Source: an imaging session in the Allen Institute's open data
# Somatostatin cells that answer one picture, one film scene or a flick of the eye

Somatostatin-expressing (Sst) interneurons are usually described as averagers. They collect excitation from many pyramidal cells and return inhibition to pyramidal dendrites, so their activity should report how busy the surrounding cortex is. About half of the 55 Sst cells followed in this mouse responded broadly, as that description predicts, and most strongly when the mouse ran. Most of the others did something more specific. Eleven responded to just one of eight familiar pictures. Five barely noticed the pictures and responded strongly to moments in a film. Four were pushed down by every flashed picture and were active in the gaps between them. Two of those four, neighbours in a higher visual area, burst when the eye moved, even in front of a blank screen.

These are observations from one session in one animal. The groups describe how cells behaved and are not established cell types.

## The circuit and the experiment

Other work has shown that Sst cells in visual cortex integrate input over wide regions and tend to prefer large stimuli (Dipoppa et al., 2018). They inhibit, and are inhibited by, interneurons that express vasoactive intestinal peptide (Vip), and the two classes have complementary preferences for contrast (Millman et al., 2020).

Here Sst cells carried the calcium indicator GCaMP6f and were imaged about 11 times a second in a four-month-old male mouse. Thirty-four lay in primary visual cortex (V1), at nominal depths of 81, 175 and 275 µm. Twenty-one lay in the neighbouring lateromedial area (LM), at 71 and 283 µm. Activity, less the signal from surrounding tissue, is given as a percentage of resting fluorescence, which includes a large background and so understates the changes.

For an hour, natural pictures flashed for a quarter of a second, with half a second of grey between flashes. One picture repeated until it changed to another, and licking after a change earned water. The mouse had seen these eight pictures in 22 earlier sessions. On 198 occasions a flash was omitted. Five minutes of grey screen came before and after the task, and the session ended with ten showings of a 30-second film. Picture responses began roughly 60 ms after flash onset at all five sites.

The mouse worked in two bouts, the first 13 minutes and about minutes 39 to 49, catching 76 of 96 changes. It caught none of the other 208, although it often kept running. Once, it stood motionless for five minutes. Running, working and resting can therefore be partly told apart.

## A quarter of the picture-driven cells answer a single picture

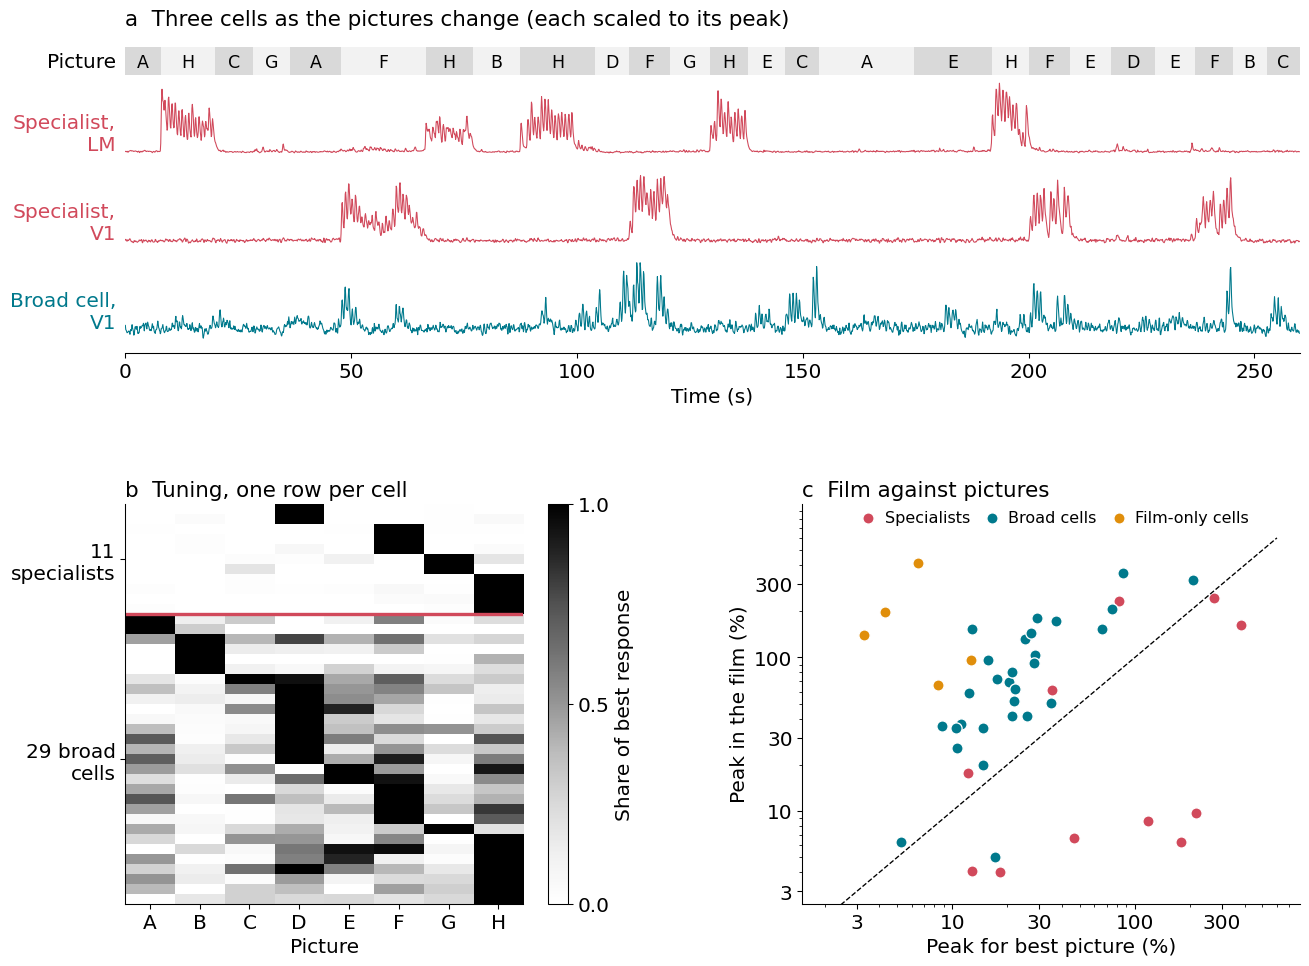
Forty of the 55 cells were clearly excited by at least one picture. Eleven of them were specialists, meaning that their second-best picture produced less than a fifth of the response to their best. Most were far inside that limit. On presentations not used to rank the pictures, the runner-up gave a median of only 2% of the best response. A specialist stayed nearly silent through picture after picture, pulsed with the flashes of its own, and stopped when the picture changed (panel a). All eleven had the same favourite in both halves of the hour.

The other 29, called broad cells here, typically responded to four pictures, and their runner-up gave a median of 58% of the best response (panel b). They were also weaker. A flash of the best picture raised a broad cell by a median of 8% and a specialist by 46%. Specialists made up 6 of 29 picture-driven cells in V1 and 5 of 11 in LM, and between them favoured only four of the eight pictures.

Removing the surrounding signal did not create this sharpness: without that step the runner-up was still only about 6%. The indicator does exaggerate the difference between strong and weak firing, so tuning in spikes is probably gentler. Nor did the specialists hold all the information. A single flash could be identified from the whole population 96% of the time, and from the broad cells alone 91% of the time, against a chance level of about one in eight.

The inhibition these cells supply should thus depend on which picture is present. A plausible explanation for the specialists is strong input from a small set of similarly tuned pyramidal cells, combined with a high threshold. Weeks of training may have sharpened them, but without unfamiliar pictures for comparison that is a guess.

## Broad cells respond far more to the film

Forty-one cells followed the film reliably, with a median correlation of 0.81 between showings. They included 27 of the 29 broad cells. A broad cell's film peak was a median of 3.3 times its peak for its best picture (panel c above). The picture peaks come only from running periods in the last 15 minutes of the task, so neither stillness nor a gradual change of focus is a likely cause.

Most specialists went the other way, with a median ratio of 0.3, though three responded more to the film than to their picture. Six of the eleven had no reliable film response, although they were still answering their pictures late in the task. Five further cells were close to being film-only. The three clearest, all in LM, reached 140 to 410% in the film and no more than 7% for any picture. An experiment using only the pictures would have called them unresponsive.

V1's broad cells also tended to peak together. Of the 22 that followed the film, 15 reached their maximum between 11 and 13.5 seconds into it. From about 17 to 23 seconds the group was almost silent.

Sustained, moving images probably suit cells that sum input over space and time better than brief flashes do. Calcium also accumulates during sustained firing, and the film was more varied and less familiar than the pictures, so the threefold difference cannot be credited to motion alone.

## Running doubles the response, and working for water adds nothing

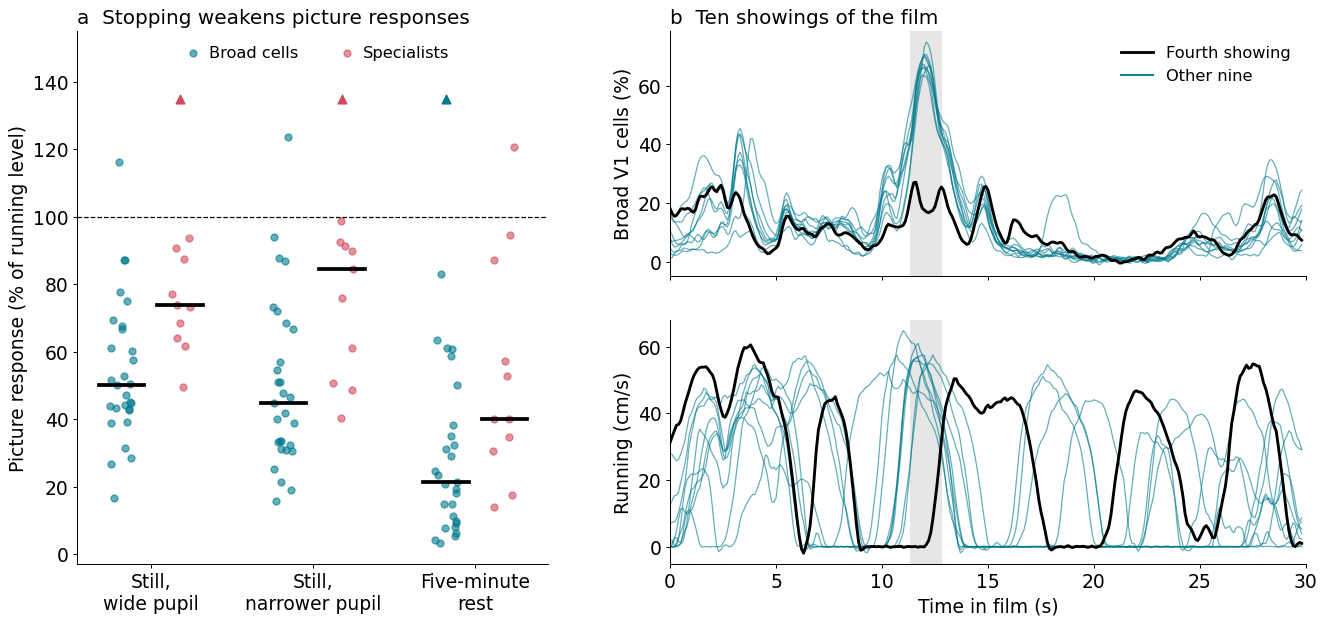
When the mouse stood still, picture responses fell in 38 of the 40 cells, to a median of 46% of their size during nearby periods of running. Shifting the running record in time never gave a value below 91%. The dependence resembled a switch, since responses at 5 to 15 cm/s were within a tenth of those above 30 cm/s.

In ordinary pauses, broad cells kept 45 to 50% of their response and specialists 74 to 85%. Pupil size explained little of this. Broad cells were halved even in pauses when the pupil stayed as wide as during running (panel a; dots are cells, bars are medians, triangles are off the scale). The effect also survived matching the direction of gaze. During the five-minute rest, when the pupil narrowed by 22%, broad cells fell further, to 21%, and specialists to 40%. Both recovered afterwards, as a loss of focus would not.

Doing the task gave no such boost. Comparing running with running, responses were about a tenth smaller during the working bouts than outside them. Only 22 of the 40 cells fell, and with just two bouts so small a difference cannot be told from slow fluctuation.

Running also did nothing for broad cells without something to see. On the grey screen it changed their fluorescence by a median of less than 0.1%. Likewise, it raised the broad V1 cells by only about one percentage point during the film's quiet stretch, but from about 6% to 11% during other scenes.

The mouse's running became partly locked to the film, correlating at 0.33 between showings, where shuffled timing never exceeded 0.18. On nine showings it sprinted through the scene at 12 seconds, and the broad V1 cells averaged 52 to 59%. On the fourth showing it set off late, and they reached only 21% (panel b). Running probably enlarges the shared peak, but the eye also jumped sideways during that scene, so this one trial cannot separate running from gaze.

Other work agrees that locomotion raises Sst activity during visual stimulation (Pakan et al., 2016), although it also raised it on a grey screen in one study (Dipoppa et al., 2018), unlike in these broad cells. The boost does not fit the simplest scheme in which running activates Vip cells and thereby silences Sst cells. More probably, running amplifies pyramidal responses and the broad cells inherit the gain.

## Five LM specialists emphasise a change of picture and most V1 cells do not

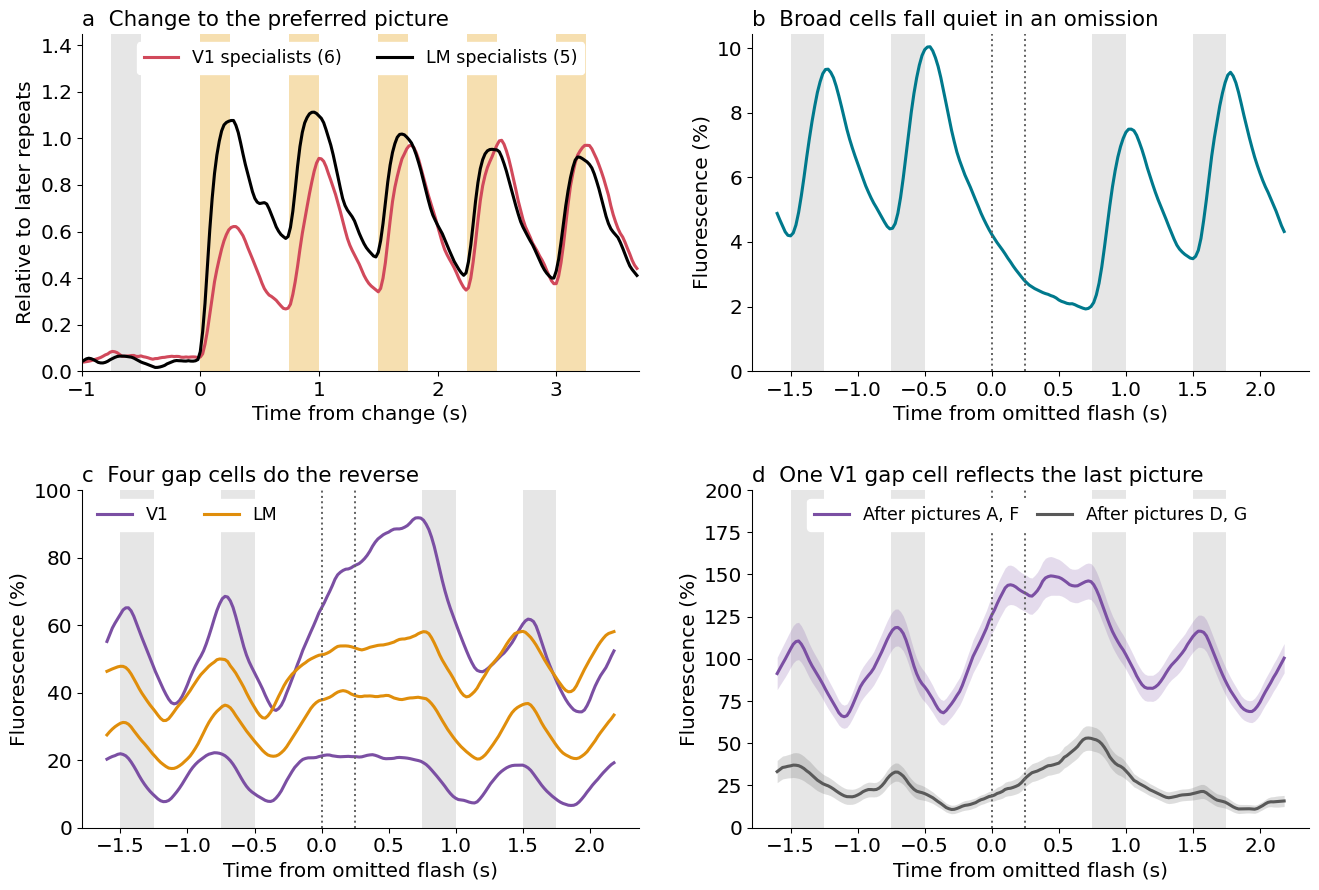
A change of picture was the event that earned water, yet V1's Sst cells as a group responded no more to it than to a repeat. In the V1 specialists, the first flash of the preferred picture reached about 63% of the peak attained on later repeats. In the LM specialists it reached 106% (panel a; shaded bands mark flashes). These numbers come from periods when the mouse was not working, so rewards and the stops that accompany them are not responsible.

Some of the build-up in V1 is calcium left from the previous flash. Allowing for its decay, and for running speed, the first response was 0.80 times the later ones across V1, and smaller in 27 of 29 cells. In the five LM specialists it was 1.07 to 1.52 times as large. If each response is counted simply as the rise from just before its flash, the V1 figure becomes 0.96 and the LM specialists reach about 2. The contrast between the groups is therefore firmer than the claim that V1 responses grow. It need not be a difference between areas, however. All five LM specialists came from one superficial site, and LM's broad cells were mixed.

Other work has found Sst cells whose responses strengthen during continued stimulation as well as ones whose responses weaken (Heintz et al., 2022). Excitatory synapses onto Sst cells are also known to strengthen with repeated use, which could offset adaptation in their inputs. If the V1 pattern holds, dendritic inhibition is slightly weaker at the moment of a change, which could help the change stand out.

## Four cells are active in the gaps

When a flash was omitted, the picture-driven cells simply decayed towards rest (panel b above; dotted lines mark the missing flash). Four other cells, two in superficial V1 and two in deeper LM, ran in the opposite phase (panel c). Flashes of all eight pictures suppressed them, cutting their signal by a third to two-thirds, and they recovered during the grey interval. On the long grey screens they were the four most active cells, averaging 20 to 52% when broad cells sat near 2%. The V1 pair followed running there, with correlations of 0.45 and 0.49, whereas the LM pair owed much of their activity to eye movements.

Three of the four just held their level through an omission. Release from suppression can explain that without any expectation of a picture. The fourth, in V1, climbed from 63% to 85% and was the only cell of the 55 to rise significantly.

That cell also carried a trace of what had just been shown. More than a second after the last picture had vanished, it stood at 145% following its two most effective pictures and at 47% following its two least effective (panel d). Running speed was similar in the two cases. The difference was already present between ordinary flashes and stayed about constant across the omission, whereas leftover calcium would have faded. The two effective pictures left the cell far above its grey-screen average of 43%, so they did more than suppress it. An after-effect of the picture, such as an afterimage, is a simpler explanation than memory.

Suppression by familiar pictures and ramping during omissions are the known signature of Vip cells in this task (Garrett et al., 2020). The gap cells may be Sst cells in which inhibition from picture-driven neighbours outweighs excitation. They may also be other interneurons. This mouse line labels some fast-spiking cells, about 6 to 10% of labelled neurons in most cortical layers and fewer in upper V1 (Hu et al., 2013).

## Two LM cells burst when the eye moves

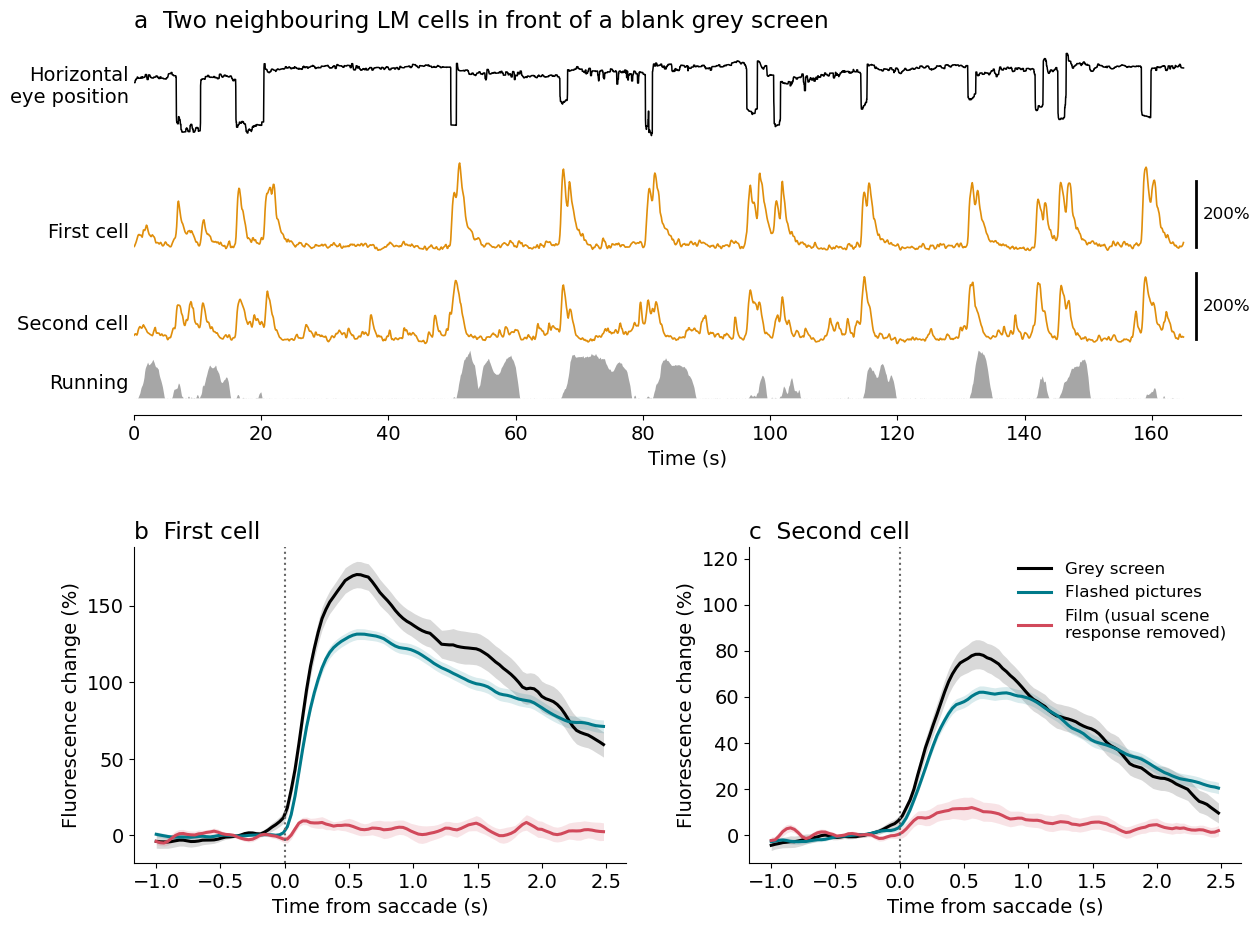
On the grey screen the two LM gap cells, about three cell-widths apart, produced large bursts together. The bursts often fell near the start or end of a run, but their real partner was the saccade, a rapid shift of the eye (panel a).

The stronger cell rose by more than 30% after 87% of the 84 saccades made on the grey screen, compared with 12% of arbitrary moments. Conversely, 65 of its 83 bursts coincided with a saccade, where chance predicts about seven. Its neighbour responded to 52% of saccades, against 7% by chance. After isolated saccades the two cells peaked at about 170% and 80%, reaching half height roughly 0.2 seconds after the movement (panels b and c). Both responded about twice as strongly to one direction as to the other. When the eye stayed in its new position they fell quiet again, so they signalled the movement and not the direction of gaze.

Locomotion does not account for this. During the task, the start of a run raised the stronger cell by 87% when a saccade accompanied it and by 6% when none did. Movement of the brain is also unlikely, because the four other cells in the same field changed by 2% or less. Five more cells elsewhere had smaller saccade responses on the grey screen, making 7 of 55 in all.

The pair's responses persisted among the flashed pictures, at about 130% and 60%, but all but vanished during the film. There a saccade raised either cell only about 10 percentage points above its usual level for the scene. Yet one moment of the film drove the stronger cell to about 420%. Perhaps most scenes suppress the pair as the flashes do, with no grey gaps in which to recover.

In a large survey, Sst cells were the class most often responsive to saccades, at 22% (King et al., 2023). Mouse V1 is known to receive a non-visual, direction-specific saccade signal from the pulvinar of the thalamus (Miura and Scanziani, 2022). A similar input could drive this pair and inhibit nearby dendrites just after each shift of gaze. But the bursts followed the movement, and a grey monitor still has edges that sweep across the retina. A recording in darkness could separate a motor signal from a visual one.

## Endings are quiet, and five bright cells answer almost nothing

Few other cells marked the end of a picture. Five, four of them in LM, rose by 3 to 9% after particular pictures disappeared. One LM cell, which fits none of the groups above, peaked twice per flash, at 0.16 and 0.50 seconds. In the other four, the late rise followed pictures that were not their favourite, which suggests a rebound from inhibition.

When the hour of flashes ended, the broad cells were back at rest within two seconds. They showed no rebound and did not continue the rhythm. Their activity evidently depends on continuing visual drive.

Five cells, all at the most superficial sites, barely responded to the pictures, the omissions or the film. Four changed by less than 2% for any picture. The fifth answered one picture with a brief rise of about 7% in the first 20 minutes, which faded as the cell dimmed. All were alive, each producing between 4 and 20 distinct calcium transients. At their best focus, all five ranked among the nine brightest cells at rest. They may have needed stimuli that were never shown, or a heavy load of indicator may have blunted their signals. Selection probably contributes too, since a quiet cell is noticed only if it is bright. Three had dimmed greatly by the time of the film, so their silence there is weak evidence.

## What this suggests about the circuit

In this mouse, Sst activity carried several distinguishable signals. The largest group reported visual drive scaled by locomotion, and the task's flashed pictures used only a small part of its range. Specialists reported one picture each and were less affected by short pauses. A few cells were most active when the screen was blank or the eye had just moved.

The inhibition itself was not measured, and neither were the pyramidal cells that receive it. The focus also drifted: 33 of the 55 cells changed more than twofold in resting brightness, in about equal numbers up and down. This prevents any conclusion about slow changes across the hour. Whether the groups reflect different Sst subtypes, or similar cells wired to different neighbours, remains open.

